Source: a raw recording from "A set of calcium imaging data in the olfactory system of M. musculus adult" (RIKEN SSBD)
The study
Two-photon GCaMP imaging in living adult mice, at several levels of the olfactory system, compares activity during nasal airflow (natural breathing, artificial sniffing or continuous flow) and during odors at several dilutions.

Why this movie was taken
It is one of many trials covering odors, dilutions and airflow patterns. Here the odor is valeraldehyde 1:1000, with one artificial sniff per 0.6 s (both inferred). The target is olfactory bulb mitral/tufted cells, probably their dendrites in glomeruli (inferred); GCaMP variant not recorded. Both panels show the same 509 x 24 µm strip, 0.66 µm per pixel. Top: gray fluorescence, lightly smoothed. Bottom: dF/F against the mean of 41-46 s, blurred 4 µm: black no change, red +30%, yellow +80%, white +150% or more, blue -25%, cyan -50%. The 188 frames, 0.106 s apart (each the mean of 3 scans), cover 41.0-60.8 s of 315 s. Odor onset, first of six presentations, is inferred at about 48 s; the offset is not given. There are no stimulus or breathing traces, and no motion, bleaching or detector-offset correction. The recording was not chosen for its content and may be uneventful.

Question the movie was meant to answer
Does fluorescence along the strip change with the sniff cycle or around the inferred odor time, and if so where, when and in which direction?

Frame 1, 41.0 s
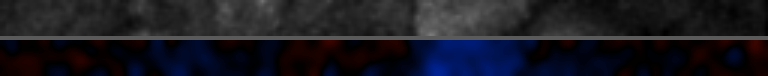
Mitral and tufted cells carry the olfactory bulb's output, and this strip probably crosses their apical dendritic tufts in several glomeruli. Each glomerulus collects axons from sensory neurons expressing the same odorant receptor. Those axons release glutamate onto the tufts, while periglomerular and other interneurons inhibit both sides of the synapse. Calcium entering through glutamate receptors and voltage-gated channels brightens GCaMP, which therefore follows excitation with a lag and reports inhibition only as a dip below resting activity. In other work, airflow alone drives about half of glomeruli, by amounts that differ with receptor mechanosensitivity [PMC13116878], so bulb activity can follow sniffing without odor. The trial asks what 0.6 s sniffs, if delivered here, do to these glomeruli, and what valeraldehyde adds from about 48 s.

Before odor, the glomeruli already differ. One brighter domain near the middle, about 70 µm wide and so of glomerular size, stands out from dimmer neuropil, through higher resting calcium, more GCaMP or better focus. Its GCaMP signal sits roughly 10% below its own 41-46 s mean, while its neighbours show only patchy, noise-like deviations. This domain probably is in or near a trough of ongoing activity and should brighten within the baseline; one frame cannot separate a sniff-locked trough from slower drift or tissue movement.

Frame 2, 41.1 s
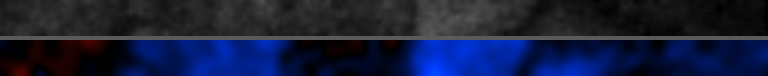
Mitral and tufted tufts in several glomeruli are losing calcium together, before the inferred odor onset. The bright middle domain falls further, to roughly 20% below its baseline mean, so at 41.0 s it had not yet reached its trough. A second domain, about 95 µm wide, drops from near baseline to about 12-15% below, and the tissue on the far side of the bright domain dims more weakly. The stretch between the two domains stays near its mean, and one end of the strip remains patchy and slightly above it.

These fairly sharp borders suggest that each glomerulus follows its own input, which argues against a uniform brightness change. Sideways tissue movement is also an unlikely cause, because fixed structures stay in place to within about 0.2 µm; a shift in depth is harder to exclude. Probably receptor-neuron input has waned between sniffs, and calcium is being cleared from the tufts; periglomerular inhibition could speed the fall. A rebound within about 0.6 s, repeated, would support sniff coupling.

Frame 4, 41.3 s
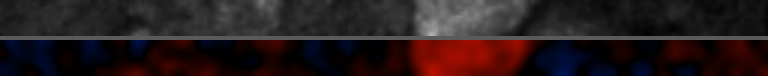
Excitation has returned to the bright middle glomerulus, still before the inferred odor onset. Its tufts swing from about 20% below baseline to near the mean by 41.2 s and roughly 17% above it by 41.3 s, a rise of nearly half from the trough. The larger second domain lags: it is still dim, even slightly dimmer, at 41.2 s, then recovers to just around its mean. The tissue just beyond the bright domain recovers weakly and incompletely.

Receptor-neuron glutamate release has probably resumed, perhaps with a new sniff, opening calcium entry into the tufts faster than it can be cleared. The lag fits other work in which glomeruli have their own sniff latencies, through differences in receptor sensitivity or local inhibition. The bright domain's borders stay put while neighbours change at different times, so tissue movement is a less likely cause. One rebound supports the trough reading, but only repetition near 0.6 s would tie it to sniffing.

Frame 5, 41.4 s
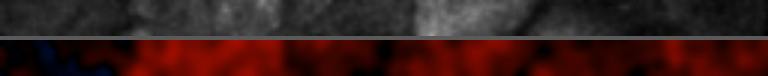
Excitation has now reached the larger second glomerulus, while the bright middle one is already past its crest. Tufts in the second domain rise from around their mean to roughly 15% above it, across the whole domain and up to a sharp border. The bright domain slips from about 17% to 12% above its mean. The tissue beyond it completes its delayed recovery and rises slightly above baseline, as does the stretch between the domains, but the far end past the second domain stays near its mean.

The second domain's lag, about one frame, therefore holds through the rise. Its receptor neurons probably fire later in the same sniff or recruit its tufts more slowly. In the bright glomerulus, clearance now outpaces calcium entry, perhaps helped by periglomerular inhibition. The weaker, wider rise could be neuropil activity or out-of-focus light. Opposite changes in two domains and a flat end argue against a uniform brightness change.

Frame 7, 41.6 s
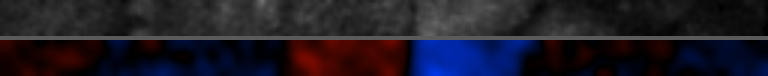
The glomeruli are now leaving excitation in the order they entered it. The bright middle glomerulus falls from about 12% above its mean to about baseline by 41.5 s and roughly 15% below by 41.6 s. The second glomerulus stays above its mean at 41.5 s, then slips just below. The stretch between them instead strengthens to around 10-15% above and remains raised across some 80 µm with sharp borders. It is therefore probably a third, late glomerulus, not the diffuse neuropil or out-of-focus signal I suggested earlier.

Because the last to peak lies between the two earlier ones, a wave or tissue shift sweeping along the strip fits poorly; separate receptor inputs and local inhibition fit better. Receptor-neuron drive has probably waned again, letting clearance empty the tufts. The bright glomerulus is back near its 41.0 s phase after about 0.64 s, consistent with 0.6 s sniffs, though one cycle cannot establish coupling.

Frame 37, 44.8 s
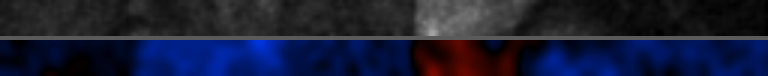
The glomeruli are still cycling before odor, with much the same order and depth as three seconds earlier, so this looks like a sustained rhythm. The bright middle glomerulus jumps to nearly 20% above its mean at 44.3 s, empties to nearly 20% below by 44.7 s, then rises again at 44.8 s. Its troughs at 41.1 and 44.7 s lie 3.6 s apart, which fits six 0.6 s sniffs. The second glomerulus again follows by about a frame and is still low at 44.8 s. The third again rises last, though by less than a frame and with a swing only about a third as large.

The bright glomerulus rises in about 0.1-0.2 s and falls over 0.3-0.4 s, probably a burst of receptor-neuron glutamate followed by calcium clearance and GCaMP's own decay. Airflow is the likely driver: in the matched continuous-airflow recording the same glomeruli show no 0.6 s rhythm over this baseline. Pulsation of blood vessels or free breathing should have persisted there, so they are weaker explanations, although no sniff trace confirms the pacing.

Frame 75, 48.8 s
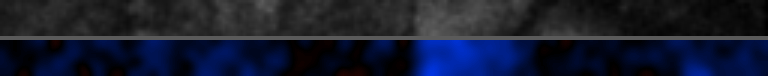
Airflow-like cycling continues in the glomeruli, with no clear valeraldehyde response in the cycle ending 0.8 s after the inferred onset. The bright middle glomerulus climbs from about 20% below its mean at 48.3 s to 12% above at 48.5 s, then sinks to about 15% below by 48.8 s, within its pre-odor range. The second glomerulus again peaks about a frame later, and the far end beyond it stays near its mean.

The bright glomerulus's 48.3 s trough falls 3.6 s after the one at 44.7 s, matching the previous interval. This strengthens the case for 0.6 s pacing. The third glomerulus reaches 17% above its mean at 48.1 s, its largest rise so far, and stays raised, with sharp borders, at 48.2 s while both neighbours have faded. Its rises vary from cycle to cycle far more than its neighbours' do, so sniffs probably recruit it weakly and irregularly, on top of its own sporadic activity.

Odor may not have reached the epithelium yet, or these glomeruli's receptors may bind this dilution weakly. A later response remains possible.

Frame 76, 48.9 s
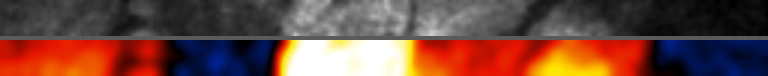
Mitral and tufted tufts in several glomeruli fire strongly together about 0.9 s after the inferred onset, very probably the first valeraldehyde response. The third, late glomerulus goes from near baseline to around 150% above its mean, the display limit, within one frame, filling about 85 µm and stopping sharply at both neighbours. This supports a separate receptor input. It no longer lags, probably because valeraldehyde suits its receptor, so a large synchronous volley of receptor-neuron glutamate opens calcium entry into its tufts almost at once.

The tissue just beyond the bright glomerulus rises by up to about 80%. The far end, largely flat during airflow cycling, gains 30-40%, so airflow and odor sensitivity differ between glomeruli. The bright glomerulus swings from about 15% below its mean to at least 30% above, about when another trough was due. The second glomerulus remains slightly below baseline, perhaps its usual trough or lateral inhibition. Such selective recruitment fits movement poorly. The same glomeruli jump together in the matched continuous-airflow recording, at about 48.6 s and without a rhythm beforehand, so odor rather than a stronger sniff is the likely cause.

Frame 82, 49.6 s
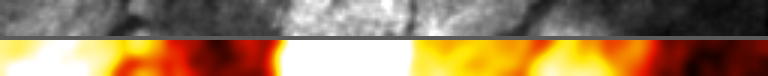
Valeraldehyde is now driving repeated bursts in the tufts, and the second burst begins in the current frame. The bright glomerulus peaks around 80-95% above its mean at 49.0-49.2 s, falls to about 20% above by 49.5 s, then jumps back to about 75%. The far end, nearly silent to airflow, reaches the dF/F display limit near 150%, eases to roughly 105% and rises again. These rises begin about 0.64 s after the first. They need not follow sniffs: two bursts about 0.6-0.7 s apart also appear under continuous airflow, so the odor itself may arrive in pulses, here perhaps in step with the sniffs.

The second glomerulus climbs slowly to 50-55% at 49.3-49.4 s and is still emptying as its neighbours refire. Its earlier dip was therefore probably its usual trough rather than lateral inhibition, which I had offered as an alternative.

Calcium no longer falls below baseline between bursts, probably because odor remains in the mucus and clearance, along with GCaMP's decay, is outpaced. The third glomerulus stays at or beyond the dF/F display limit, but its raw fluorescence dims after about 49.3 s and turns up again by 49.6 s, so it too is re-excited.

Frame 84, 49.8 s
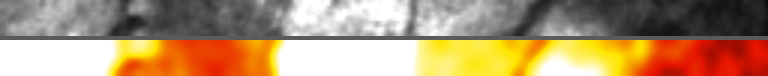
The second valeraldehyde burst now spreads through the glomeruli, with the bright, far-end and third glomeruli rising together and the second glomerulus again behind. The far end climbs to the dF/F display limit near 150% by 49.7 s and stays there, while the bright glomerulus reaches about 110% and then eases to just under 100% by 49.8 s. The second glomerulus climbs from about 20-25% to roughly 50% and is not yet falling. Its receptor neurons probably respond more weakly and later to each odor pulse. The order only partly matches airflow cycling, because the third glomerulus, last to airflow, is now among the first.

The bright glomerulus crests higher than in the first burst, probably because calcium left over from that burst adds to the new entry or odor is still building in the mucus. The third glomerulus and the far end, judged from raw fluorescence, only about match their first crest, so they may be near receptor or indicator saturation.

The dim tissue at the opposite end also gains about 20%, through weak recruitment or light from active neighbours.

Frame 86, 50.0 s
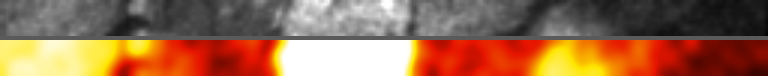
The second valeraldehyde burst is ending, and the tufts are losing calcium at different rates in different glomeruli. The bright glomerulus empties fastest, from just under 100% above its mean to about 65% by 49.9 s and roughly 30% by 50.0 s. The second glomerulus holds near 50% for another frame before slipping to about 35%, so its lag persists into the decline. The far end falls only to about 115%. The third stays beyond the display limit, but its raw fluorescence dims by 50.0 s.

Receptor-neuron glutamate release has probably waned as this odor pulse passes, with calcium clearance and periglomerular inhibition lowering tuft calcium. Slower emptying at the far end could reflect longer receptor firing or a larger calcium load.

Just beyond the bright glomerulus, across a dark gap that is probably a vessel, a compact domain drops from about 140% to 90% at its core. It is probably a separate odor-responsive glomerulus. Fixed borders with unequal falls argue against movement.

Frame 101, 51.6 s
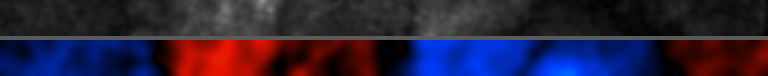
The valeraldehyde drive has collapsed within about a second, and several glomeruli now sit below their pre-odor activity. The third glomerulus has gone from beyond +150% to about +30% by 50.7 s, then to about +5% by 51.6 s. The far end has dropped from about +115% to roughly 10% below baseline and barely cycles. The bright glomerulus stays about 36% below its mean from 50.7 to 51.4 s, almost twice as deep as any earlier trough and without any visible cycle, before recovering weakly to about -20%; the compact domain beyond it is also low.

Sniffing probably continues, because the second glomerulus cycles throughout, from about +20% to -11% and back in about 0.6 s, with dim tissue at the opposite end in step. Selective suppression therefore fits lateral or presynaptic inhibition by periglomerular and other interneurons, or adapted receptor neurons. Losing only the odor drive would restore baseline cycling. Nor is it a missed sniff: under continuous airflow the bright glomerulus falls just as far after the same odor, from a steady baseline.

The second and bright glomeruli start rising in the same frame at 51.5 s, although one weak cycle cannot show that their lag has changed.

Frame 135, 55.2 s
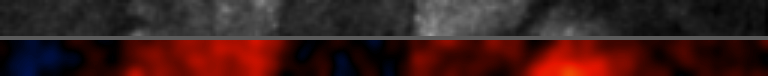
The suppression after the odor has lifted, and the glomeruli are largely back to airflow-like cycling. The bright glomerulus, stuck well below its mean until 51.4 s, again swings from about 15% above to 20% below and back to 15% above between 54.5 and 55.1 s. Its 54.9 s trough comes 6.6 s after the one at 48.3 s, which fits eleven 0.6 s sniffs, so the pacemaker kept its phase through the odor response, as external airflow would.

Recovery is uneven. The compact domain overshoots, from roughly 20% below to nearly 30% above at its peaks, about a frame later than the bright glomerulus. The second glomerulus crests near 25% and stays slightly raised at its trough. The third, the strongest odor responder, cycles only faintly around its mean, and the far end remains mostly a little below.

Valeraldehyde has probably cleared, while local inhibition fades or receptor neurons recover from adaptation. The compact domain's overshoot may be rebound. It and the raised second glomerulus also follow this odor under continuous airflow, so both are probably after-effects of odor rather than of sniffing.

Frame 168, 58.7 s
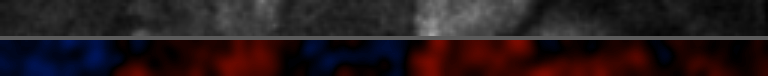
The glomeruli have settled into airflow-like cycling, yet the odor's after-effects differ between them. The bright glomerulus runs from roughly 10% above its mean at 58.0 s to nearly 25% below at 58.5 s, then back to about 10% above by 58.7 s. That trough follows the 54.9 s one by 3.6 s, again six sniffs, so the pacing still holds.

The second glomerulus's crest has sunk steadily to about 10%, and it now empties below its mean, so its post-odor elevation is fading. The third still barely cycles, weaker than before odor, probably because its strongly driven receptor neurons remain adapted or inhibited.

The compact domain again peaks late, but its crest has declined from about 25% to 15-18% while its trough stays a little below its mean. A fading rebound fits this better than a lasting rise in sensitivity. A slight dip across nearly the whole strip at 58.6 s is mostly the usual staggered trough, with the bright glomerulus already refilling; it leaves little room for a blood-flow contribution.

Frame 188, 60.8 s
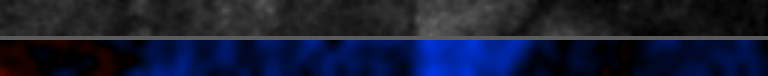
The glomeruli complete another airflow-like cycle, but odor after-effects have not all gone. The bright glomerulus empties to just over 20% below its mean at 60.3 s, rises about 16% above it at 60.5 s, and is back near 17% below by 60.8 s, its full pre-odor swing. Its 60.3 s trough follows the 58.5 s one by 1.8 s, three sniffs, so probably airflow still paces receptor-neuron glutamate release.

The second glomerulus now crests at only about 5% above its mean and empties to 7-8% below, around half its pre-odor swing. Its slow elevation has gone, yet its sniff response stays weak, probably through lingering adaptation or inhibition. The third rises about 12% at 59.5 s but otherwise swings only a few percent, so its recovery is partial and irregular. The compact domain peaks near 12% and dips below its mean, as before odor, so its rebound has faded.

At 60.4 s nearly all tissue dips while the bright glomerulus is already refilling, which excludes uniform dimming. The far end, nearly flat before odor, shares that dip by about 5%, so blood flow or scattered light may contribute to these small swings.

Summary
Each olfactory bulb glomerulus pools axons from sensory neurons sharing one receptor type. Their glutamate opens calcium entry into mitral/tufted tufts, which GCaMP reports, while interneurons restrain both sides of the synapse. From 41.0 to 48.8 s, several glomeruli cycled every 0.6 s, very probably driven by airflow. The bright middle glomerulus swung 15-20% either side of its mean, the second followed by about 0.09 s, and the third, weak and irregular, came last.

At 48.9 s, the third glomerulus leapt to about +150%, the display limit, and the far end and compact domain were recruited too, very probably by valeraldehyde. Two bursts about 0.6 s apart ended near 50.0 s. The bright glomerulus then fell about 36% below its mean and stopped cycling visibly between about 50.7 and 51.4 s, while the second cycled throughout. The bright glomerulus's rhythm returned weakly from about 51.5 s and was near its earlier strength by about 53 s. Elsewhere, after-effects faded unevenly, some lasting to 60.8 s.

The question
Yes for the sniff cycle. Fluorescence cycles at 0.60 s in most of the strip, strongest in the bright glomerulus (about 17% amplitude), weak in the third and nearly absent at the far end. Troughs at 41.1 and 60.3 s are 32 periods apart. The matched continuous-airflow recording of the same glomeruli has no detectable 0.6 s rhythm (about 1-2%), which ties it to pulsed airflow rather than heartbeat or breathing. Sideways movement is negligible. No sniff trace exists and the airflow labels are inferred.

Around the inferred odor time, the answer is clear in place and direction. Most of the strip rises at 48.9 s, the third glomerulus most, while the second joins later and weakly. By 51.6 s, the bright, compact and far-end domains lie below baseline. The same map of rises, and the dip in the bright glomerulus, follow odor time under continuous airflow, so valeraldehyde is very probable. The paired bursts also recur there, so they may reflect odor pulses rather than sniffs.

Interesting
1. Airflow and odor sensitivity differ between glomeruli. The bright one cycles strongly yet responds moderately to odor, whereas the far end barely cycles but reaches about +150%. In other work, airflow responses differ between glomeruli in a way that suggests receptor-specific mechanosensitivity [PMC13116878]; sensitivity to background odor is an alternative. I am confident of the difference, not its cause. Test with filtered air at varied flow rates and an odor panel, across repeats.

2. Suppression is selective. The bright glomerulus loses its rhythm for nearly a second while the second keeps cycling. It falls as far under continuous airflow, so missing sniffs do not explain it. Interneuron inhibition, receptor-neuron adaptation or lost tonic drive could. The suppression is clear; the mechanism is a guess. Test by imaging receptor-neuron terminals alongside the tufts, blocking GABA receptors locally and varying odor duration.

3. After-effects differ. The third glomerulus, driven hardest, cycles faintly with partial recovery. The compact domain overshoots, then fades to its pre-odor range. The second is first raised, yet ends cycling at about half its earlier amplitude. Slow elevation of the second and compact domains also follows odor under continuous airflow, so recent odor probably reshapes resting and airflow activity; adaptation against rebound is a guess. My confidence is moderate. Test whether these recur across all six presentations and scale with dilution.

